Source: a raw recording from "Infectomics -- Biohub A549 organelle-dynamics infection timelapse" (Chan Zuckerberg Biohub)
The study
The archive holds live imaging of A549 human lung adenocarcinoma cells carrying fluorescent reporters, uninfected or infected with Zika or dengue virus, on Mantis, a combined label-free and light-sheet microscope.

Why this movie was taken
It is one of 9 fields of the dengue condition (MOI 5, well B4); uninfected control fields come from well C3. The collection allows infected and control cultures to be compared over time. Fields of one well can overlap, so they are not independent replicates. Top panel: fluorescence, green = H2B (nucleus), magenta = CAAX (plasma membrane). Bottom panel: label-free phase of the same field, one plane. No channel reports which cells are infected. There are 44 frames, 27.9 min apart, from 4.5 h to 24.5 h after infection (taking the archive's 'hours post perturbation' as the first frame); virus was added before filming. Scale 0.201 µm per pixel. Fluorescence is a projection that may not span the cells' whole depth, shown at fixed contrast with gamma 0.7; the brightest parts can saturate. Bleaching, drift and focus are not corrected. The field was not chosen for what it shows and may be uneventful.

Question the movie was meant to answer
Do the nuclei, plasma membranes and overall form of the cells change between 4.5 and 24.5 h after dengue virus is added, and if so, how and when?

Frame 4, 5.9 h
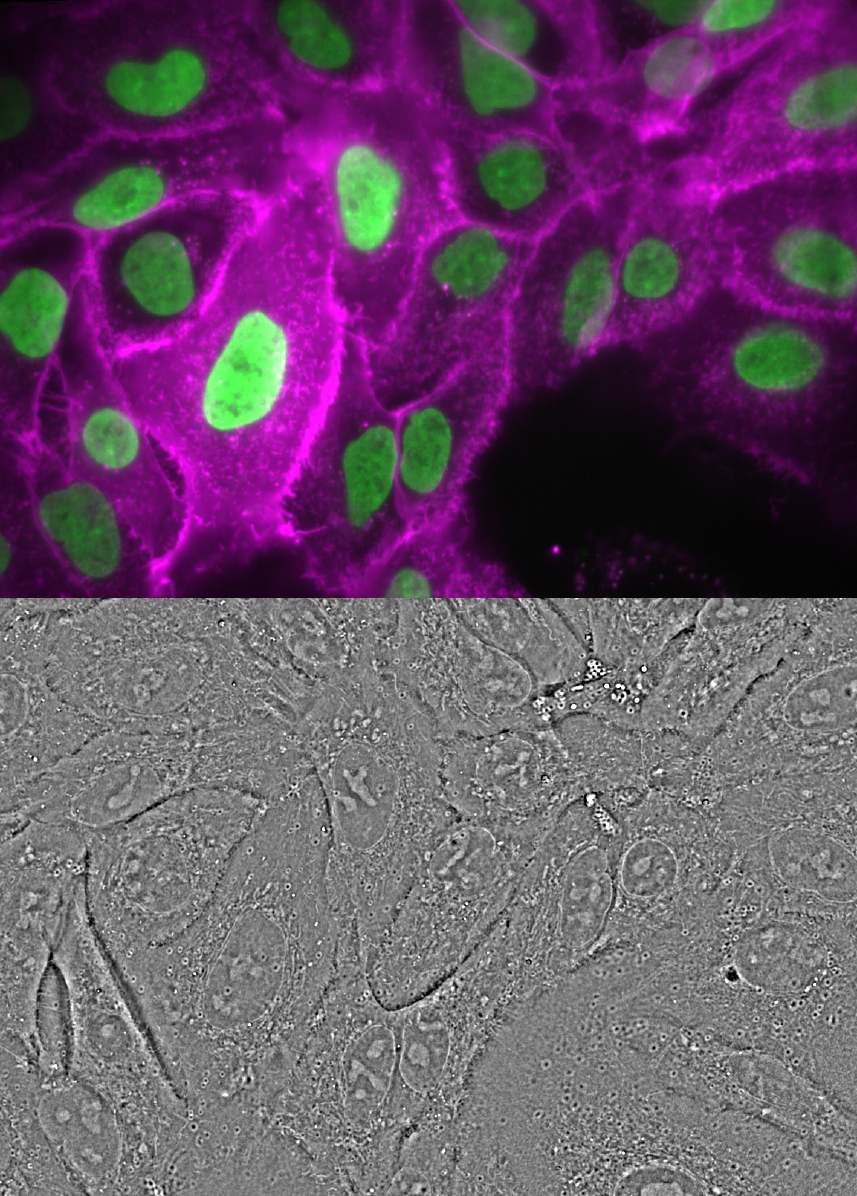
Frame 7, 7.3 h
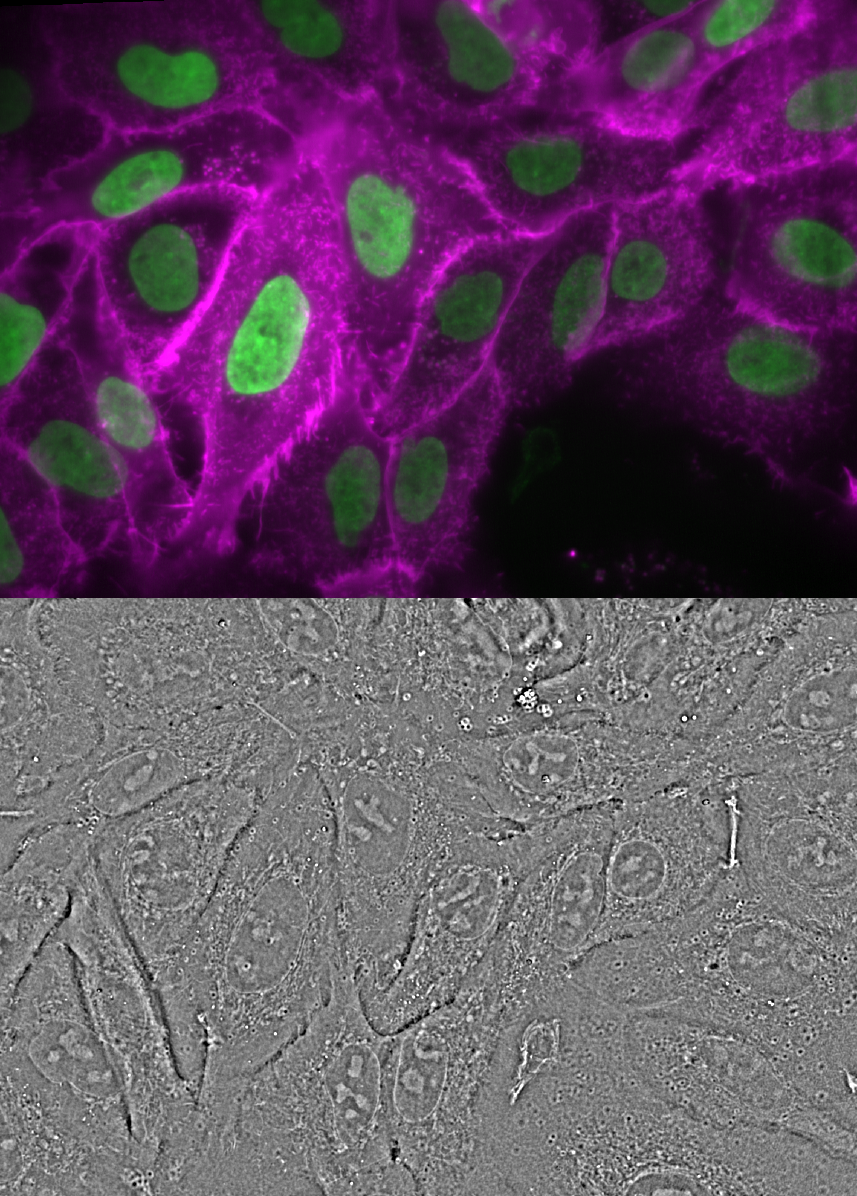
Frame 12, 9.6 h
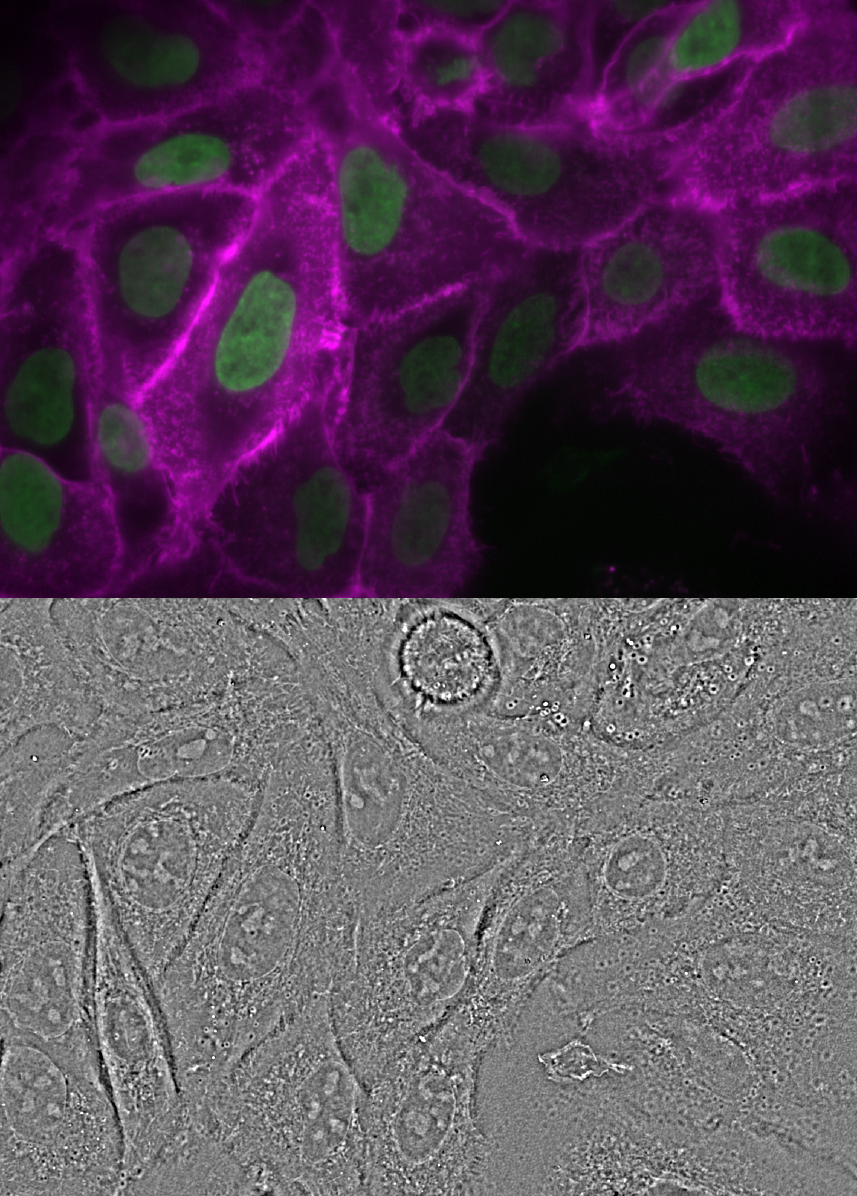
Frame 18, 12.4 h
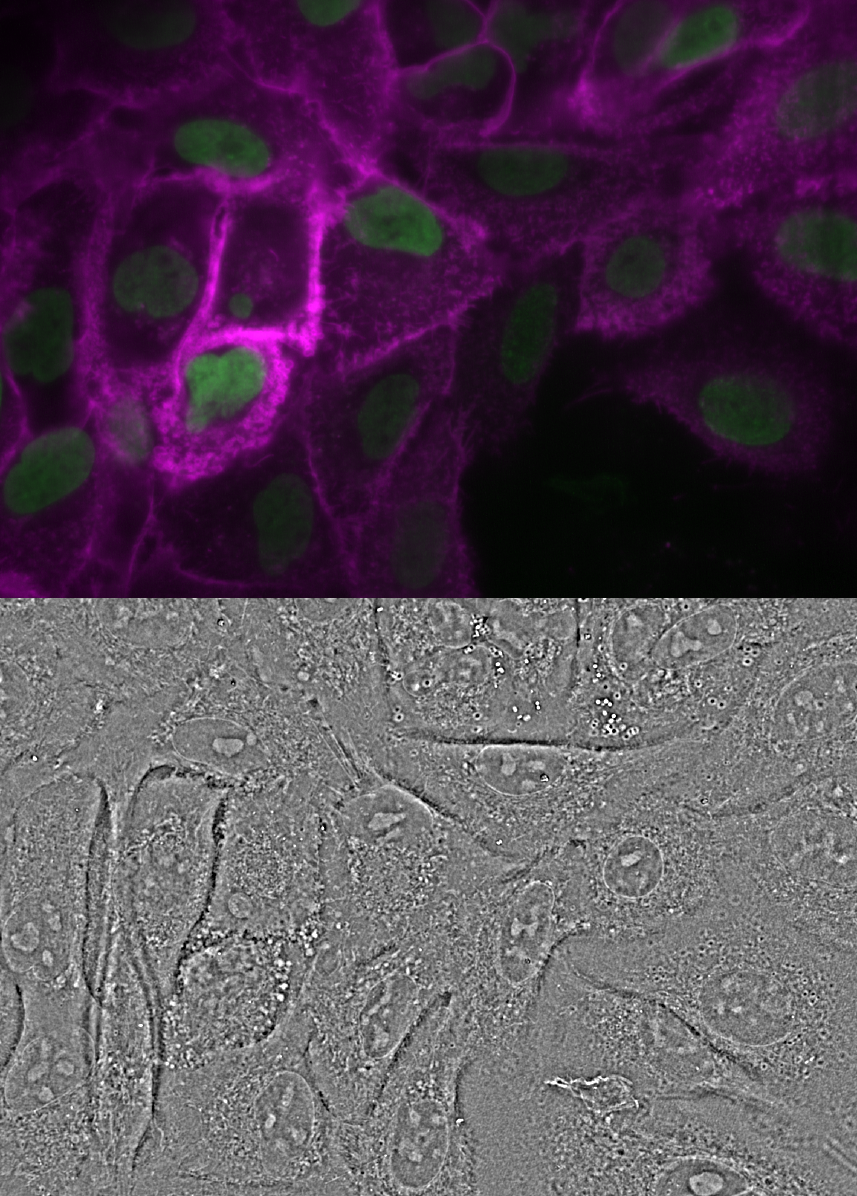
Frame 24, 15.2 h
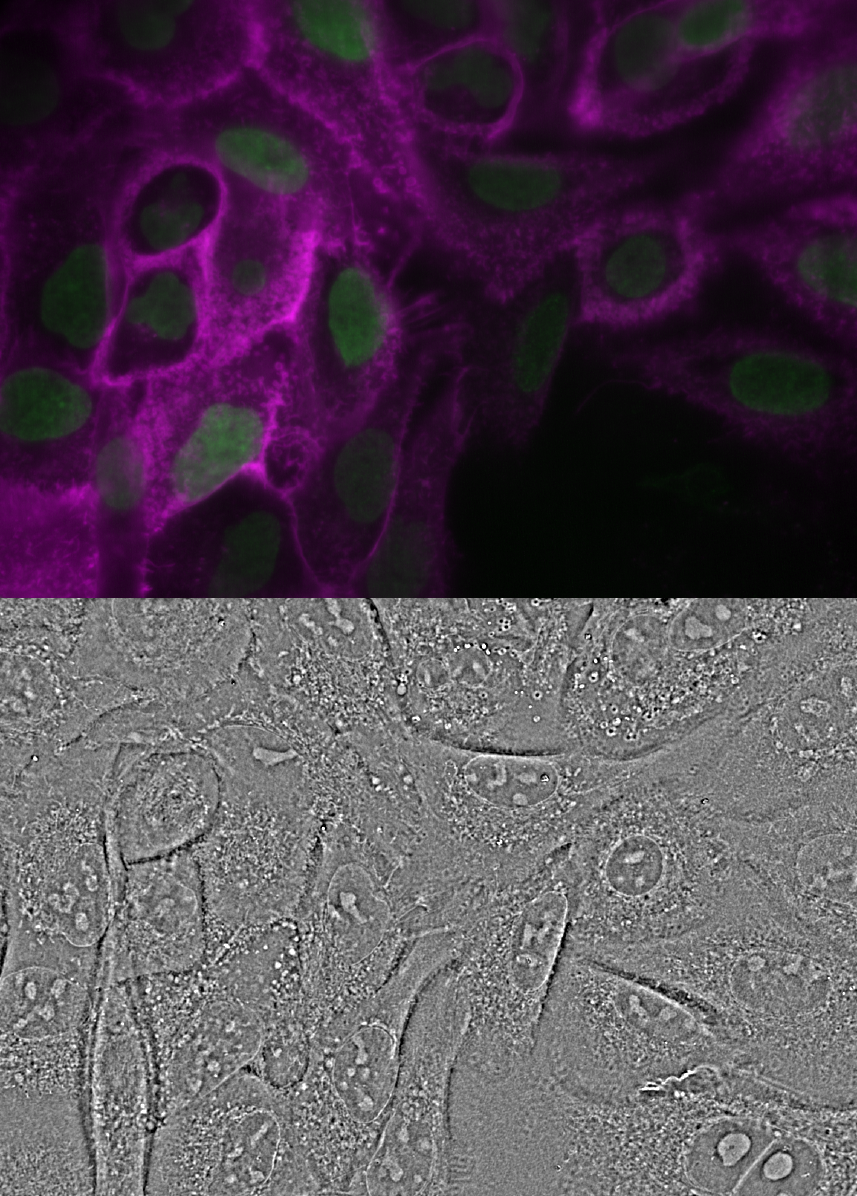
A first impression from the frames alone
Cleavage with nearly all chromatin on one side and no long mitotic delay: a misplaced furrow is a serious alternative to a monopolar spindle. Seen: the cell is spread at 10.5 h, with coarser H2B texture that may be prophase. It is round with clumped chromosomes at 11.0 h and cleaved at 11.5 h, with almost all H2B in the lower body. Both bodies bleb, and the lower daughter then forms a strongly lobed nucleus. Established: a monopolar spindle with a working checkpoint usually delays mitosis for hours, and unbalanced polar contractility can displace a furrow. Inference: passage within about 56 minutes weakens the earlier guess of a monopolar arrest. The chromatids may have separated, with both sets ending on one side of a shifted furrow, or the checkpoint may have been bypassed. The lobed nucleus fits two sets fusing into one.

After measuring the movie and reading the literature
One daughter cell kept nearly all the chromosomes
In a dengue-exposed culture, one large lung cancer cell split in two within an hour, leaving about 96% of its measured chromatin in one daughter and a small micronucleus in the other; the cause is untested, and only 2 of about 10 divisions in the exposed well, against 0 of about 10 in controls, were this unequal.

What cannot be tested comes first: there is no spindle or infection marker, no z-stack and no frame closer than 28 min, so neither mechanism nor a viral role can be decided here.

The event itself is real, in one cell. The cell with the brightest H2B is spread at 10.5 h, round with a single chromosome mass at 11.0 h and cleaved at 11.5 h, both bodies blebbing. The lower daughter then forms a large lobed nucleus. The upper has only a micronucleus, which the reader did not mention, holding 3.1-3.6% of the pair's H2B at frames 17-22. Projection could fake an empty daughter at frame 16, when round cells are under-read. It is unlikely to do so for hours, and the daughters sum to 93% of the mother while neighbours fell to 53-87%. That spread also shows how rough the reference is.

The reader is right that there was no long mitotic delay: 56 min at most, and evenly dividing cells, controls included, take one to two frames. This counts against an arrested monopolar spindle. But no frame shows two separated chromatid masses in this cell, so the shifted furrow is not shown either.

A milder second case, in another dengue field, passes from a horseshoe or double plate to a split with about 11.5% in the smaller set and a lobed main nucleus. That figure is from one frame, unchecked for saturation. Both unequal dividers (2 of 2) had the largest nucleus segmented in their field. I did not measure evenly dividing mothers, and one large control nucleus divided evenly, so a link to polyploidy is only a suggestion. I put an abnormal non-bipolar spindle at 40%, a displaced furrow or off-centre bipolar spindle at 33%, and monopolar with checkpoint bypass at 15%.

Grossly unequal divisions were 2 of about 10 in dengue and 0 of about 10 in control, scored by eye and unblinded in one well each; p about 0.47. Misshapen nuclei also occur in controls. The nearest opened paper reports extra centriolar foci, multipolar spindles and mispositioning in dengue-infected HeLa (PMC5303270). Cleavage from drug-induced monopolar spindles is known (PMC5797227), as is furrow instability from unequal pressure (PMC8065111). What is left is one live, measured example in A549.

In that pair, the micronucleus swelled from 398 to 1,046 px and faded while its cell stayed spread to 24.5 h; the chromatin-bearing sister shrank and blebbed at 17.5 h. Minute-scale imaging with tubulin and centrin would decide the mechanism.

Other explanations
1. Bipolar anaphase with both sets on one side of a displaced furrow or off-centre spindle (the reader's alternative), about 33%. For: fast exit, vigorous blebbing, heart-shaped nucleus; the double plate in the second case. Against: two separated masses are never seen in this cell, though a 28 min gap and projection could hide them.
2. Monopolar or unresolved spindle with checkpoint bypass, about 15%. For: single mass with a hole at frame 15 and single mass at frame 16. Against: no long delay; evenly dividing cells, controls included, also take one to two frames.
3. Projection, focus or segmentation hides a second set, about 3%. For: round-stage H2B is under-read. Against: daughters sum to 93% of the mother, at or above all neighbours (53-87%), and the upper daughter shows no main nucleus for hours.
4. Other, including a cell already dying, about 9%. Against: both daughters respread; the lower shrinks only about 6 h later.
Dengue as cause: not shown (2 of about 10 against 0 of about 10). Lobed nuclei are present in control field 002002 from its first frame.

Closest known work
Nearest opened: PMC5303270 (keyword passages). DENV-2 in HeLa raises centriolar foci and gives multipolar spindles and impaired spindle positioning, by immunofluorescence. Same: dengue with abnormal mitosis. Left as new: a live, quantified one-sided division in A549 (one cell, plus one milder case), with no link to infection shown.
PMC5797227 (passages): drug-induced monopolar cytokinesis. Same: cleavage without a bipolar spindle. Differs: drug arrest and CDK inhibitor, no virus.
PMC8065111 (passages): unequal pressure between halves destabilises the furrow, and polar blebs relieve it. Differs: no one-sided chromatin in the passages read.
PMC6721694 (not opened, search extract): polyploid cancer cells undergo multipolar division after heat stress.
PMC5180086 (not opened, search extract): Zika causes mitosis abnormalities in neural progenitors.

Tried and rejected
An automatic local-texture detector for mitoses gave many false hits and was replaced by visual scans of montages and event crops. Automatic pair segmentation merged touching daughters. The seeded measurement finished the target and only part of the second case before an error; its 3.7% for frame 7 of the second case is an obvious mis-split (474 px) and is not used. No calls remained to rerun it, so control symmetry is mainly by eye, with three measured pairs: 2,872 against 3,074; 259 against 305; 699 against 681. Dengue: 5,203 against 5,449 and 1,523 against 1,112. Measurements against a clean contrast: two dengue pairs with two proper nuclei read about 1:2 (main 778 against 1,579 at frame 21; field 001001 481 against 940 at frame 35), so a share of one third lies within ordinary focus error; 3-4% does not. Unscored: two dengue events (edge; out of focus), two control events (edge; no visible H2B).

